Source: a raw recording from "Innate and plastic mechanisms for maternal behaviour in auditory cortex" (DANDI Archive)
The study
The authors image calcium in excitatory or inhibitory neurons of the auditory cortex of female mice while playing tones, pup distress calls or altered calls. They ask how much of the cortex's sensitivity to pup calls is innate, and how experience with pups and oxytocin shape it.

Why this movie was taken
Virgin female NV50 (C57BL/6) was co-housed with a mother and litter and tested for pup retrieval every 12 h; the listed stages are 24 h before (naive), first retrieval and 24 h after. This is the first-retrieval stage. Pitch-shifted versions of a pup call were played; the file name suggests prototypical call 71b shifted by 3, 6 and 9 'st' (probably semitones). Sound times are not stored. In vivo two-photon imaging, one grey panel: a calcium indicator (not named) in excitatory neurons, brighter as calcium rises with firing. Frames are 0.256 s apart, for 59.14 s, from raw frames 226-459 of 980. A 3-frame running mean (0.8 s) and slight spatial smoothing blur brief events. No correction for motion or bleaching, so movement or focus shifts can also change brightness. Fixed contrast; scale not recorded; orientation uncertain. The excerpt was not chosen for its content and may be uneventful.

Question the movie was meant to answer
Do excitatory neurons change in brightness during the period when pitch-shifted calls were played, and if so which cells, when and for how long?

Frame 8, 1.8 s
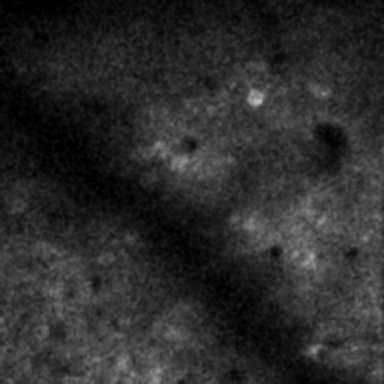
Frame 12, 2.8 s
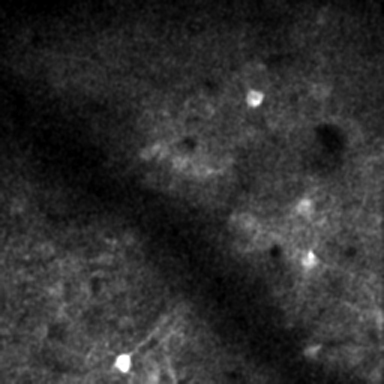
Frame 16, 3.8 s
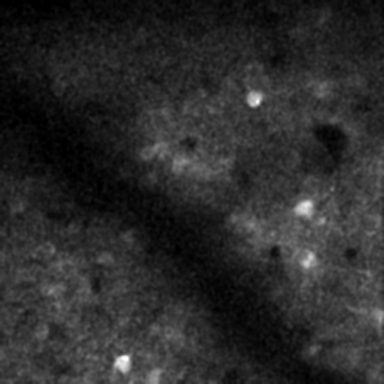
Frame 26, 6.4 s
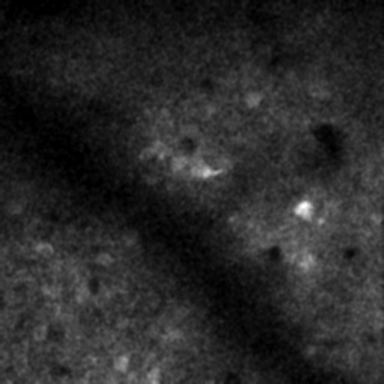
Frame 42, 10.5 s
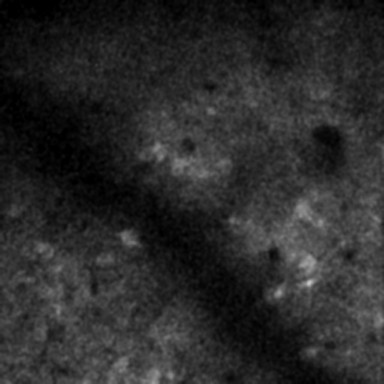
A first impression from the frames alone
The three noted tissue slips are each followed within about a second by a shared rise in activity. Small sideways slips were noted near 2.0, 34.5 and 45.8 s. Each comes shortly before a shared event: the volley with neuropil glow at 2.6-2.8 s, the weak shared rise with neuropil glow near 35 s, and the paired burst of the upper and isolated neurons at 46.6 s. In mice, movement and arousal are known to change auditory cortical activity, and sounds can themselves trigger movements. Either could link slip and volley. The rises outlast the slips and involve only certain cells, so simple displacement is a poor explanation, but three cases are few.

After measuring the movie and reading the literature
Brain wobbles coincide with brief glows in hearing cortex
In one minute of imaging, the three strongest field-wide brightenings in a mouse's hearing cortex coincided with small shifts of the tissue, but two further shifts brought almost none, other recordings rarely show the match, and a movement artefact cannot be excluded.

What cannot be tested comes first. The recording has no calcium-independent channel, depth reference, video or sound times. Whether a slip is a body movement, and whether the glow is all calcium, is therefore inference. A test I could run came out against a clean effect: after removing the part of the neuropil signal shared with the dark vessel, its correlation with displacement falls from 0.59 to 0.29, p=0.055.

What is seen: the three largest neuropil brightenings of the minute, +9.1, +7.8 and +4.9%, all lie near a tissue slip, 3 of 3. The slips are about one raw pixel or less, and the one at 34.8 s is uneven across the field. But there are five slips, not three, and only 3 of 5 come with a neuropil rise. ROI activity after slips exceeds circular shifts at four thresholds; neuropil does so at three of four.

'Followed by' is too strong. Slip and glow rise together twice, and once the glow peaks first, with two neurons jumping after it has almost ended. Only one of three glows clearly outlasts its slip. None of 6 bright neurons follows slips above chance.

Other recordings give little support. None of 5 shows the correlation; 3 of their 15 largest glows lie near a slip. Pooled slip-triggered ROI activity leans the same way (p=0.056, 16 slips in 4 movies; neuropil p=0.10), most clearly in the same mouse.

Processing and excerpting matter. The 0.77 s running mean blurs order and could make slip and glow look simultaneous; it would not create either. The clip is 234 of 980 raw frames, chosen without regard to content, but the idea arose from this clip, so its p values are optimistic. No depth correction was made. The vessel brightens as much as tissue in 3 of 3 events and looks wider at 2-3 s: a depth shift or out-of-focus activity would do this. Against a uniform light change, brightening is patchy across 41 blocks; against pure artefact, several cells light in sequence in the first event.

I favour movement- or arousal-linked activity at about 45%, a movement-linked brightness artefact at 30%, coincidence at 25%. The claim covers one minute in one mouse. The biology is already published: brief twitches, spontaneous or sound-triggered, accompany activity in a subset of excitatory auditory cortex cells (PMC13326863), and running raises ongoing activity (PMC10499203). Nothing new is established. The source paper could not be opened. Practical point: check call responses in unaligned movies against displacement.

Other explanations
1. Depth shift, light-level change or other movement-linked brightness artefact makes most of the glow: about 30%. For: vessel brightens as much as tissue in 3 of 3 events and the link weakens once that is removed; the large vessel measures 71-73 px at 2.0-2.8 s against 64 +/- 3; the patchy map can also come from a depth shift, and maps of events 1 and 3 resemble each other (r=0.56; 0.46 and 0.21 for the other pairs). Against: round vessel area and vessel/shoulder contrast are not clearly changed; separate cells light in sequence in event 1. Vessel light may be out-of-focus neuropil activity, so this test is not decisive; regression on it may also remove real signal.
2. Coincidence or selection of a striking minute: about 25%. For: 5 slips, 3 of 15 glows elsewhere near a slip, the hypothesis was formed on this movie so its p values are optimistic. Against: r=0.59 with no circular shift as high, weak same-direction ROI trend elsewhere.
3. Sound-evoked activity with a sound-triggered twitch: part of the 45%, not separable without sound times; neuropil autocorrelation shows no clear period.

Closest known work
PMC13326863 (opened), nearest: two-photon imaging of excitatory layer 2/3 auditory cortex neurons; brief whisking with whole-body twitches, spontaneous or tone-triggered; 399 of 6,359 neurons (6.3%) modulated by spontaneous whisking. Same: short movements linked to a subset of excitatory cells. Differs: movement measured directly, registered images, known sound times, tones not pup calls. Left as new: only image slip as a proxy and a neuropil glow in a retrieving female, neither established here.
PMC10499203 (opened, passages): running raises ongoing activity (335 of 647 neurons positively, 155 negatively correlated with speed). Differs: sustained running.
PMC8387235 (opened, passages): maternal retrieval, auditory cortex units and photometry; passages found do not address this.
PMC9905016 (abstract only): sound-evoked visual cortex activity predicted by small body movements.
PMC7318612 (abstract only): depth-motion artefacts in multiphoton imaging, the main rival.

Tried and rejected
Registration driven by bright cells (rejected). Plain sideways displacement alone (unlikely: about one raw pixel, glow remains after registration). Uniform gain change (disfavoured by patchy block map). Gross focus loss (not seen in structure correlation or round vessel; mild shift not excluded). Regular sound schedule (no clear period). Slip-locking of single neurons (0 of 6). Frame-to-frame speed as proxy (r=0.29). My earlier statement that the glow outlasts two slips was withdrawn: it holds clearly for one.

